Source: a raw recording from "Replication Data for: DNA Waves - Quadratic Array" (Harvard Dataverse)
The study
The authors drive solutions of purified, fluorescently stained DNA by pressure through a square array of fixed micropillars and film them. DNA length (1 to about 166 kbp), concentration, buffer and pressure vary between recordings. It is cell-free: nothing is alive or enzymatically active.

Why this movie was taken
It is one condition in that collection and was not chosen for what it shows, so it may be uneventful. Phage lambda DNA (48.5 kbp), 400 ng/µL in 5x TE with beta-mercaptoethanol (inferred 3%), nominal pressure 400 mbar; when pressure was switched on or off is unknown. Single panel, widefield fluorescence, 10x, field inferred to be mid-array. Grey is DNA-bound dye (YOYO-1 per the paper); brightness roughly follows local DNA amount and illumination. Pillars (about 18 µm pitch) and walls are dark. Consecutive raw frames, no averaging: 225 frames, 21.0 ms apart, 19 ms exposure, 39.95 to 44.67 s of a 120 s recording. About 1.60 µm/pixel (inferred). Contrast is fixed within this movie (gamma 0.8) and not comparable with others. Single molecules are not resolved, flow direction along the channel is not recorded, and fluid can pass several pillars between frames.

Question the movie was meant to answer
How is DNA fluorescence distributed across the array at this pressure, and does it change over time?

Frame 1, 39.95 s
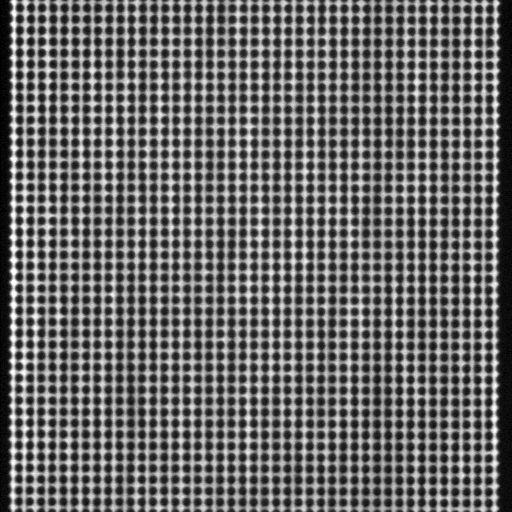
The system is a crowded solution of lambda DNA being pushed through a lattice of fixed pillars. Each 48.5 kbp molecule is about 16 µm long if pulled straight, nearly one pillar spacing, but at rest it coils to a micrometre or two. At 400 ng/µL, about four times the overlap concentration by a published estimate for this DNA and buffer [PMC10893274], neighbouring coils interpenetrate, so the fluid should be elastic as well as viscous. Flow through the gaps stretches and shears the coils, and thermal motion recoils them. Their relaxation time was measured at 1.43 s in the same line of work [PMC10893274]; coils that pass pillars faster than this carry elastic stress forward. In square pillar arrays such solutions can form large travelling waves of DNA concentration [PMC10893274]. The recording tests whether that happens at nominally 400 mbar.

DNA now fills every gap across the channel, with no empty zones or large dense fronts. It is not perfectly uniform: faint richer and poorer streaks, a lane or a few wide, run parallel to the side walls over many pillars, and the wall-side lanes are brightest, particularly on one side. The streaks probably follow flow lines along the channel, with DNA drawn out and mixing slowly between lanes. Wider gaps at the walls or uneven illumination could explain the bright edges. One frame cannot show whether the fluid is moving, in which direction, or whether the streaks persist.

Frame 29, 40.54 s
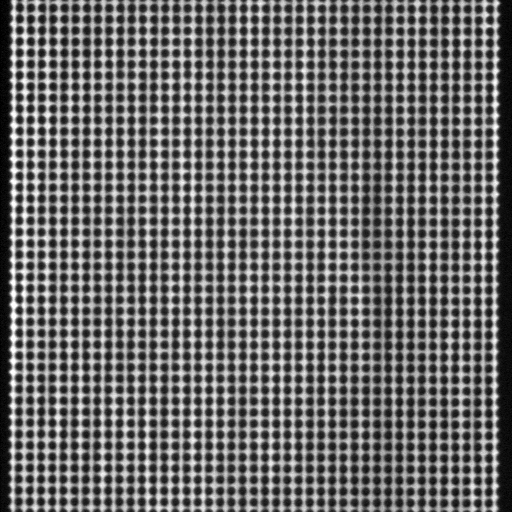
The DNA solution is moving: fine richer and poorer streaks in the open lanes keep most of their pattern from one frame to the next but lose it within about 0.1 s. Diffusion could not do this, because even a free lambda coil would need minutes to wander one 18 µm pillar spacing, and entangled coils longer. The streaks drift toward one end of the channel at roughly 1–2 mm/s, so pressure-driven flow is probably carrying unevenly concentrated fluid that way. Weaker, slower pulses in the sheltered gaps between successive pillars hop the opposite way, so part of the motion must be a disturbance rather than carried DNA.

One DNA-poor band, roughly three quarters of the way across from the brighter wall, stays in nearly the same two or three lanes throughout. By 40.54 s its middle is clearly darker, and it is offset by about a lane along its length. Meanwhile the lanes from the brighter wall to mid-channel become a few per cent richer, so DNA is being redistributed across the channel. Fluid poorer in DNA is probably being fed repeatedly down that path, rather than one parcel sitting still. Elastic stress could be sustaining it, but uneven supply from upstream would look similar. The rest of the array remains filled, with no dense front.

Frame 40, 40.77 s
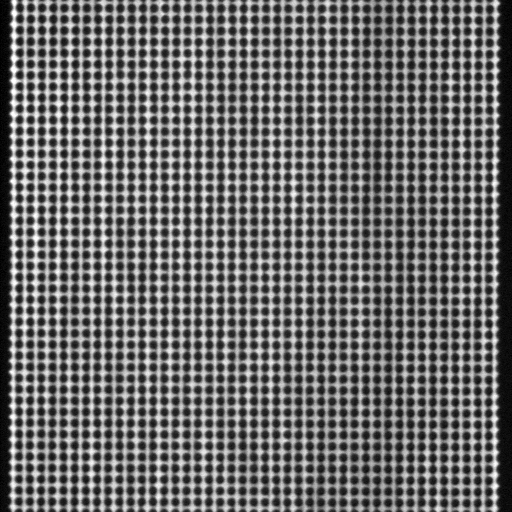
The DNA-poor path is lengthening and widening, while the lanes toward the brighter wall gain DNA. At 40.54 s the poorest fluid lay near mid-field; by about 40.7 s equally poor fluid reaches one end of the field, some fifteen pillars farther on, in the direction the streaks drift. By 40.77 s the band has widened from about five to nine lanes at mid-field, with nearly the same depth, about 16% below the typical lane, and it fans toward the brighter wall at the other end. DNA cannot diffuse across lanes in 0.2 s, so either fluid is crossing between lanes or a wider depleted stretch has been carried in. Elastic stress from stretched, entangled coils could drive sideways exchange, though uneven supply from upstream remains possible.

Between the brighter wall and mid-channel, short DNA-rich streaks keep being replaced, but the lanes as a group are now about 7% richer than at the start. The opposite change in the band argues against a lamp or focus effect: DNA is moving from one side's share to the other's. No compact dense front has yet crossed the array.

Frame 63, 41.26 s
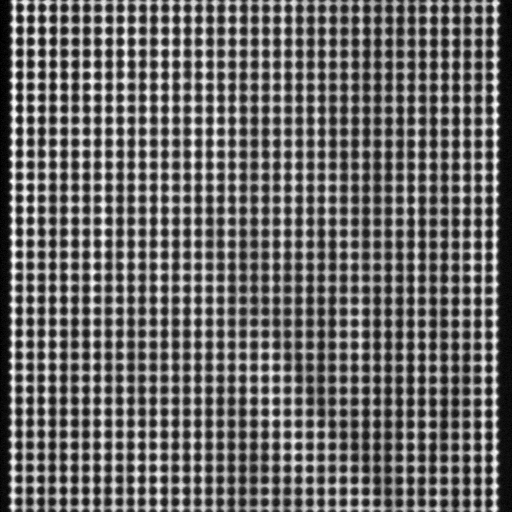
The DNA-rich and DNA-poor fluids are reorganising into an oblique pattern. Depletion spreads from the lengthwise band toward mid-channel, while the original band remains but is less sharp. From about 40.85 s, a slanted DNA-rich band enters at the end where the depletion had fanned out, and it soon exceeds the time-average for its lanes by about 13%. By 41.26 s it slants across roughly a dozen lanes, with a depleted strip, sharpening as it advances, along its leading side.

Between 41.09 and 41.26 s, the boundary between rich and poor advances about four to five pillars toward the opposite end, roughly 0.5 mm/s. It keeps its form between frames, so this is the pattern's own motion; the fine streaks drift the same way but faster, so DNA is probably passing through the front. Stretched, entangled coils could create such a tilted front if elastic stress builds up and pushes fluid between lanes, and oblique DNA waves are known from other circular-pillar arrays [PMC10603618]. An uneven parcel tilted by different lane speeds remains possible, though one carried passively should keep pace with the streaks.

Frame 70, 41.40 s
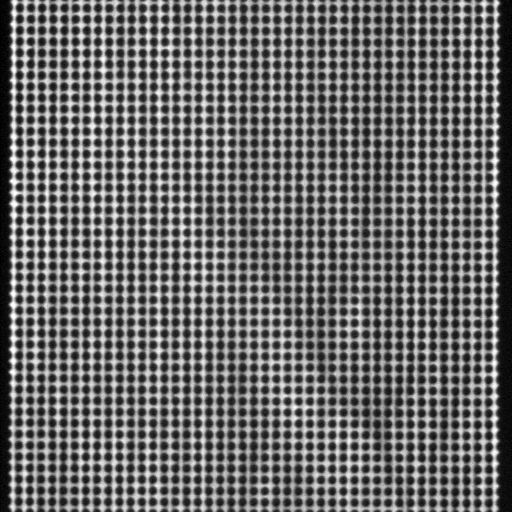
The tilted boundary between DNA-rich and DNA-poor fluid is now travelling as a unit. The depleted strip and the richer fluid along its flank both advance about four pillars in 0.15 s, steadily and in the same direction as before, while keeping nearly the same slant and lanes. That is roughly 0.5 mm/s, well under one pillar per frame, so sampling should not disguise its direction.

Lanes moving at different speeds would keep shearing the strip. Its nearly constant tilt weakens that explanation for this interval, although an earlier episode could have created the slant. A tilted parcel simply carried along also fits poorly, because the fine streaks in the open lanes drift the same way faster than the front; a coherent wave with DNA passing through it is more likely. Coils moving at least this fast pass a pillar every 35 ms or less, far below the 1.43 s relaxation measured for this kind of lambda DNA solution [PMC10893274], so elastic stress should accumulate and could sustain the front. Behind the rich flank, a weaker depleted stretch persists.

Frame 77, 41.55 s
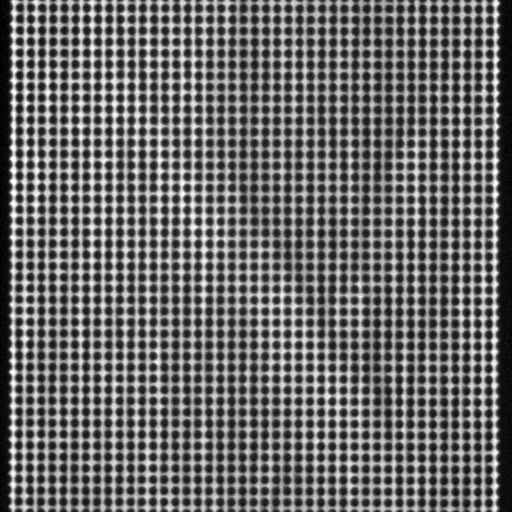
The oblique front keeps travelling in the same direction and reaches its strongest contrast so far. The boundary moves about four pillars in 0.15 s, close to the earlier speed, and the slant is largely kept, which again argues against simple shearing between lanes. The DNA-rich band behind it does not disperse: by 41.55 s it is a continuous ridge across some fifteen lanes, 10–15% above average, and the area of strongly enriched fluid has grown by about half since 41.40 s. The depleted fluid ahead of it is as poor as before or slightly poorer. Passive mixing would blur both, so flow is probably still gathering DNA into the ridge, perhaps because elastic stress in stretched, entangled coils pushes fluid between lanes.

Farther from the brighter wall, a richer patch now borders a depleted lane ahead of the front. With the original boundary it makes the depleted fluid look roughly V-shaped, the second side less distinct. Paired oblique fronts would fit an elastic wave in which stressed coils push fluid sideways both ways, but a separate structure tied to those lanes could look the same.

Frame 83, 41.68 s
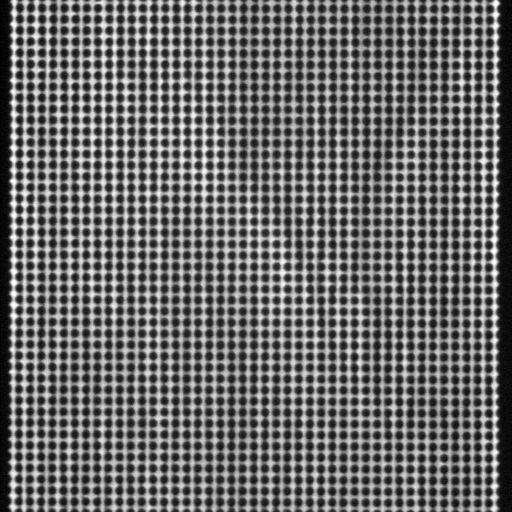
The oblique front keeps advancing while richer DNA solution replaces the depleted fluid along its middle. The leading rich patch and the mid-channel rich flank move roughly three to five pillars in 0.13 s, in the same direction and at a speed similar to before. The sharp depleted strip of 41.55 s shrinks to a shallower, more diffuse dip, broken into lengthwise streaks. Fading this fast cannot be diffusion; flow is probably drawing rich and poor fluid into thin, interleaved filaments, although DNA-richer fluid simply arriving behind the front would look similar.

The second side of the V, farther from the brighter wall, hardly advances, its rich patch and neighbouring depleted lanes staying near the same pillars. That weakens my suggestion of paired travelling fronts, and also argues against the whole V being carried as one parcel. Elastic stress may be sustaining a slower structure there, or successive parcels may be following the same depleted path.

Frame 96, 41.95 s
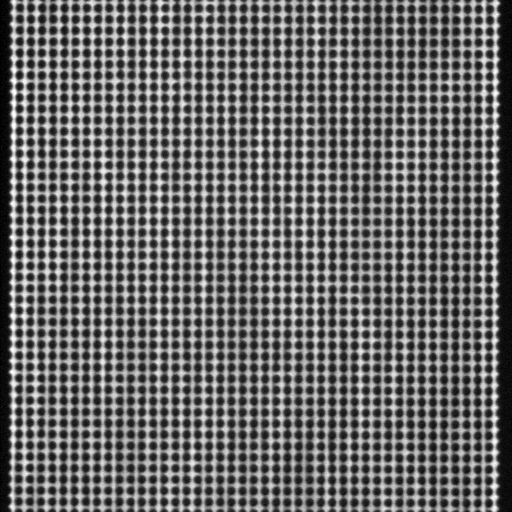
The travelling oblique front has broken up in mid-channel, leaving the DNA more evenly distributed there. Its rich ridge narrows and keeps moving the same way at roughly 0.3–0.6 mm/s, still compact at 41.87 s; by 41.95 s only a faint remnant is left, in the middle of the array. The ridge therefore fades inside the field rather than leaving it. DNA-richer fluid then occupies the lanes that were most depleted, drawn out as narrow streaks. Probably flow stretched and interleaved the rich and poor fluid once whatever was gathering the DNA stopped; coil diffusion is far too slow.

The depletion farther from the brighter wall survives as a slanted boundary that creeps forward only a pillar or two for most of 0.27 s, while fine streaks around it change. A passing parcel should have moved on, so this contrast is probably being renewed by flow, either by elastic stress holding a slow boundary or by a local irregularity in those lanes. Below it, the lanes that had carried the original DNA-poor band are already filling with richer fluid. This more uniform state may be a pause between fronts, but one passage cannot establish recurrence.

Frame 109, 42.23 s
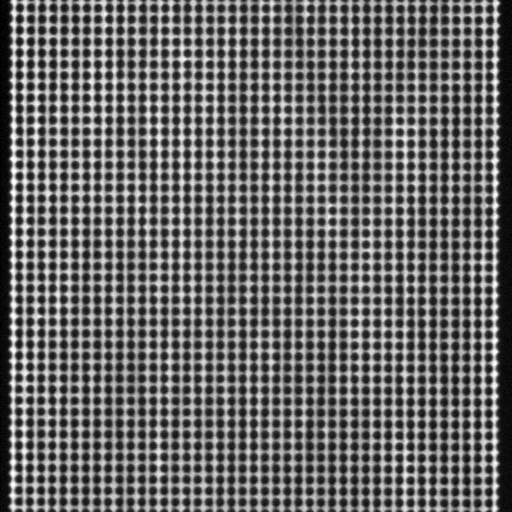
The DNA-poor path far from the brighter wall is being refilled, and what is left of the depletion lies on either side of it. Lanes that were about 7% poor at 41.68 s now match or slightly exceed the typical lane along much of their length, while the lanes flanking them on both sides are about 5% poorer. The fluid has thus reversed which lanes carry more DNA, in roughly half a second, far too fast for diffusion.

Farther along in the direction of drift, two thin depleted lines meet in a small V on these lanes, and a compact DNA-rich patch sharpens its side toward the far wall. That boundary creeps the same way as the earlier front, at roughly 0.1–0.25 mm/s, half its speed or less, while fine streaks pass within a few frames. It is probably renewed by fluid passing through it. Elastic stress from stretched, entangled coils could push DNA sideways and keep the edge sharp; flow disturbed by something fixed in those lanes would look similar. Elsewhere, finely streaked DNA remains nearly even, with less contrast than at any time since the front appeared.

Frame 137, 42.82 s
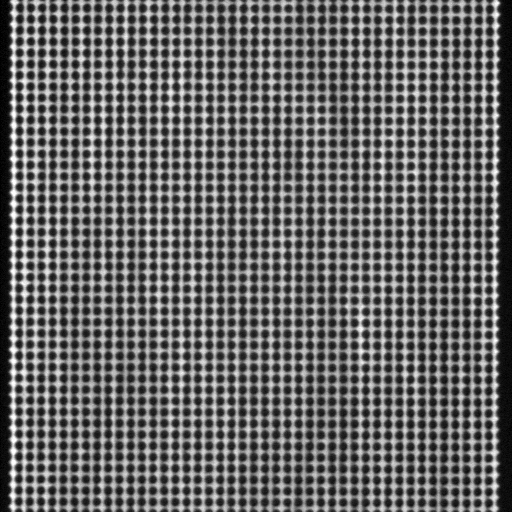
The flow now keeps a lengthwise DNA-rich band where the depleted band used to be, and no second front crosses the array. Far from the brighter wall, five or six adjacent lanes run about 4–7% richer than the typical lane along the length of the field. The lanes beside them toward mid-channel have become the poorest, about 5–8% down. The compact rich patch on the slanted boundary keeps creeping the same way and reaches the end of the field by about 42.6 s, leaving a small V of poorer fluid there.

Drawing DNA into some lanes and out of their neighbours this steadily needs continued sideways exchange or a persistent supply; diffusion could do neither. Within the band, one narrow rich line stands at the same few pillars, sharp by 42.82 s. Stressed, entangled coils may be holding a preferred path there, or something fixed may be obstructing the lane. Toward the brighter wall, fine streaks turn over within about 0.1 s without building up, so the solution is still flowing unsteadily, with only modest large-scale contrast.

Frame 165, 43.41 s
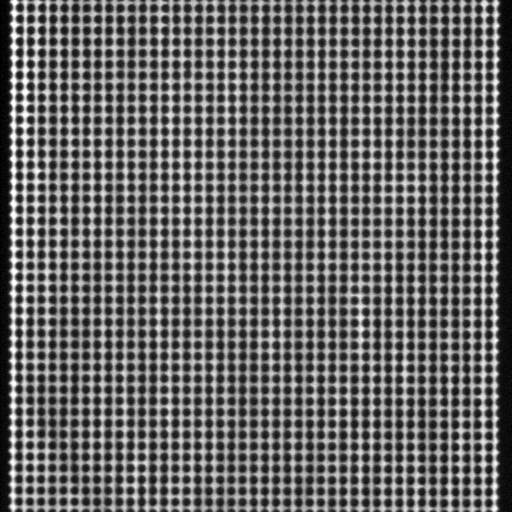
A DNA-rich patch runs the length of the brighter wall while the contrast farther across weakens. It enters at one end of the wall-side lanes from about 42.95 s, some 11% above their average, and travels about 35 pillars by 43.41 s, in the direction the earlier front took. That is about 1.6 mm/s, three times that front's pace and within the range of the fine streaks, so it is probably a richer parcel carried by the flow. Illumination or wider gaps alone cannot explain this passing change, though they may still set the wall's baseline brightness.

Behind it, a poorer slanted strip a few lanes wide has appeared beside the wall since about 43.2 s and advances much more slowly, roughly 0.4 mm/s. Fast parcel and slow strip share the same lanes, so the slow pattern cannot simply be moving with the fluid; elastic stress pushing fluid sideways could sustain it.

Far from that wall, the rich band and its poor mid-channel flank have both faded into fine streaks. The narrow rich line there recurs at the same pillars throughout, which favours a fixed local cause, such as an irregular pillar, over repeated upstream supply.

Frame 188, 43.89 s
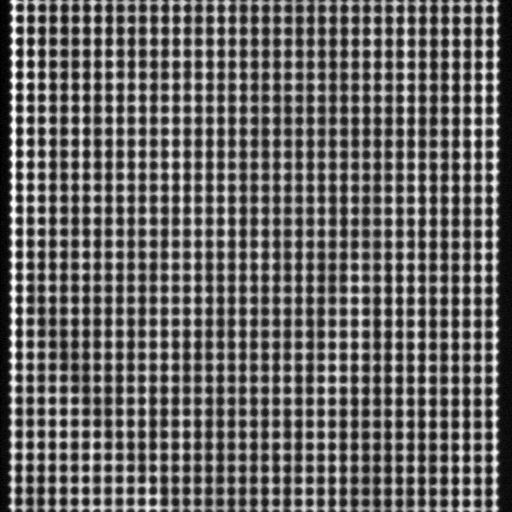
A second wave is forming from two oblique arms, so the even mid-channel state looks like a pause rather than an end point. The slanted DNA-poor strip beside the brighter wall does not mix away: it has advanced six to nine pillars since 43.41 s, and after about 43.7 s it sharpens, with DNA-richer fluid gathering along its trailing side. Its wall-side end leads and its mid-channel end trails. Between 43.72 and 43.89 s it moves three or four pillars, about 0.4 mm/s, toward the same end as the first front. Such sharpening argues against simple mixing; elastic stress from stretched coils could be pushing fluid sideways.

From about 43.5 s a mirrored poor line with a rich flank enters on the other side of mid-channel, slanting the opposite way. It climbs about eleven pillars by 43.89 s, close to 0.5 mm/s, in the same direction. Two arms of opposite slant moving at a similar pace fit paired waves, as seen in other circular-pillar arrays [PMC10603618]. The far arm's rich flank now reaches the pillars where the narrow rich line always stands, which makes that spot look wider without showing that it has moved.

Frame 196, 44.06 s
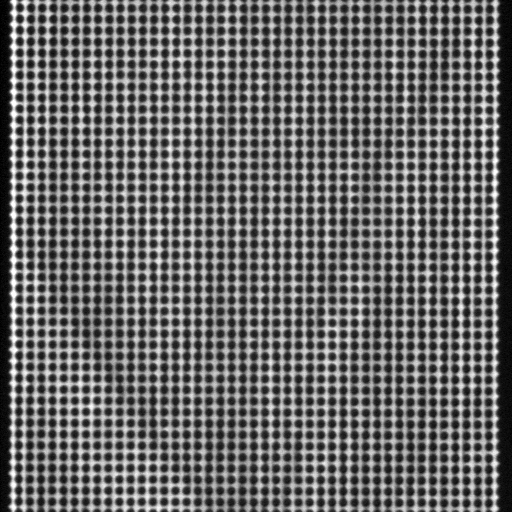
The second oblique DNA-poor front is now crossing the array as a coherent structure. In the lanes near the brighter wall it advances about four to five pillars in 0.17 s with nearly the same slant, roughly 0.5 mm/s, similar to the first front. Its clearest depletion also shifts three or four lanes toward mid-channel, and DNA-richer fluid follows in the same lanes and strengthens along its trailing flank. A second passage at a similar pace favours repeated elastic bursts from stretched, entangled coils over a one-off uneven parcel, but two fronts do not establish a rhythm and recurrent uneven supply remains possible.

Farther across, the mirrored arm advances too, by about two or three pillars, and now extends as a thin poor line toward the far wall with richer fluid behind it. It is slower and fainter than the near arm, so the two sides share a direction without yet moving at the same pace. The bright spot that stays in place on that side is the fixed one seen before, so it says little about the wave.

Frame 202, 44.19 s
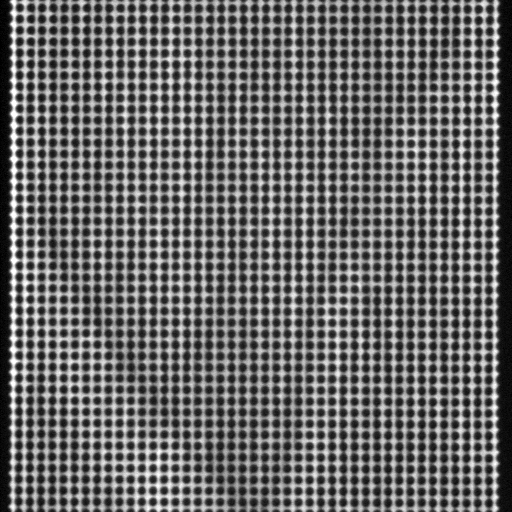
The second wave keeps crossing the array, its front near the brighter wall now reaching deeper into mid-channel. Within individual lanes the depletion advances about three pillars in 0.13 s, the same way as before, at roughly 0.4 mm/s. The DNA-rich patch behind it moves up and becomes richer, keeping the trailing boundary sharp. Passive mixing would blur that edge, so flow is probably still pushing DNA across lanes, perhaps driven by elastic stress in stretched, entangled coils, though an arriving richer parcel could also sharpen it.

On the far side, the mirrored arm also advances about three pillars the same way and gains contrast, with a rich flank that runs past the fixed bright spot toward the trailing end. Depleted fluid now lies between two oppositely slanted rich flanks that converge behind in mid-channel. Their shared pace suggests they are arms of one V-shaped wave spanning the channel.

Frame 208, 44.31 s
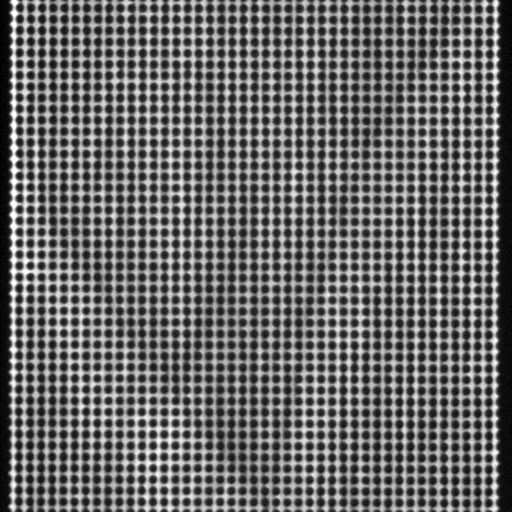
The two oblique DNA-poor fronts now join into one broad V: its arms lead toward the side walls and its apex trails in mid-channel. Over 0.13 s the arm near the brighter wall advances about three pillars and the far arm two to three, the same way as before, at roughly 0.3 to 0.5 mm/s. The apex has just entered at the trailing end of the field. This shared pace strengthens the idea of one coupled wave across the array, perhaps stressed, entangled coils pushing fluid sideways along both arms, though a V-shaped uneven parcel remains possible.

The wave as a whole is still gaining contrast: the DNA-rich band behind the near arm is now about 15–20% above average in its core, and the area of strongly enriched fluid continues to grow. Only right beside the brighter wall does the depletion become a little shallower. On the far side the step from poor to rich sharpens and extends toward the apex. Flow must therefore be concentrating DNA along both arms faster than it draws rich and poor fluid together.

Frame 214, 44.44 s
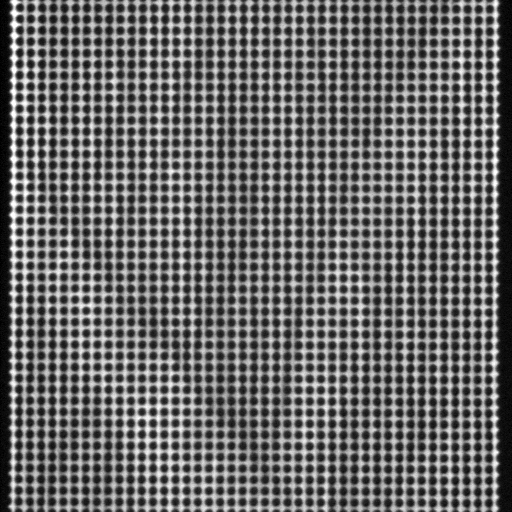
The V-shaped wave is still advancing, with its contrast shifting from the outer arms toward the apex. Over 0.13 s both arms and the apex move about three pillars the same way as before, roughly 0.4 mm/s. The rich band behind the arm near the brighter wall lengthens into a continuous oblique ridge and stays as rich as before. The depletion ahead of it near the wall narrows to a weak slanted trail, so the step from poor to rich there drops by about a fifth.

The far arm's step also softens somewhat, its depletion breaking into lengthwise streaks, but its rich flank remains a clear oblique edge and keeps moving. Toward the apex, by contrast, the step grows. Flow is probably drawing poor fluid into filaments along the outer arms while still gathering DNA where the arms converge. The broad mid-channel dip remains between the arms.

Elastic stress could be relaxing along the older, outer parts of the wave as it builds near the apex, but brightness alone cannot show stress.

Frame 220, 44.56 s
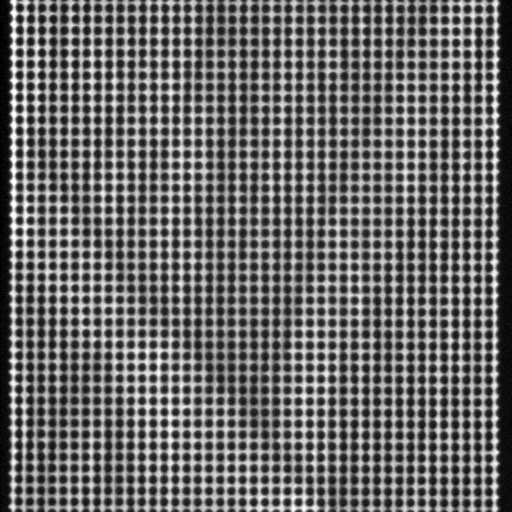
The V-shaped DNA-poor wave keeps travelling the same way, and its trailing apex is being pinched between two strengthening rich flanks. Over 0.13 s the arm near the brighter wall advances about three pillars and the far arm about two, while the apex moves three to four, roughly 0.5 mm/s. Richer fluid closes in on both sides, leaving the apex a narrower, better-defined dip, and the step from poor to rich there rises by more than half. Sideways pushing by stressed, entangled coils could pinch it this way, although richer fluid arriving behind would look similar.

Behind the near arm's rich ridge, poorer lanes follow at a similar pace, so the ridge is bounded by depleted fluid on both sides. The rich spot at the field's trailing end lies on the continuation of this ridge, close to where it meets the far arm's flank, rather than being a separate wave. Crossing arms of this kind would give the diamond-like patterns described for DNA in other square arrays [PMC10893274].

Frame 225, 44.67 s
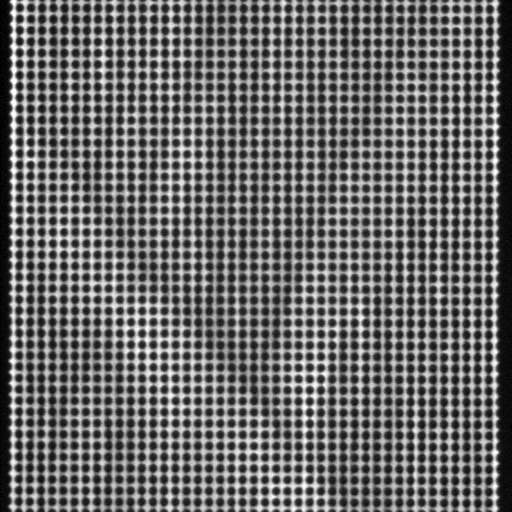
The V-shaped DNA-poor wave is still travelling and still strengthening as the recording ends. Over about 0.1 s the apex and both arms advance roughly two to three pillars the same way as before, about 0.3 to 0.5 mm/s. The ridge behind the arm near the brighter wall now exceeds average by 20% or more in mid-channel, the richest DNA in the recording, and the far arm's flank brightens beside the apex. Stressed, entangled coils could be pushing DNA sideways along both arms, though richer fluid arriving unevenly would look similar.

The near ridge continues past the apex toward the field's trailing end, with poorer lanes behind it, so the two arms appear to meet and cross rather than end in a point.

Over these 4.7 s, DNA fills the array without lasting gaps but never settles: one oblique front crosses and breaks up, a more even pause follows, and a V-shaped wave then grows across the channel. The fronts move at about 0.5 mm/s, while a rich parcel along the wall travelled at about 1.6 mm/s, so the fronts are not simply carried by the fluid. Recurrent elastic instability is the likelier explanation, but brightness alone cannot show stress or wholly exclude fluctuating supply.

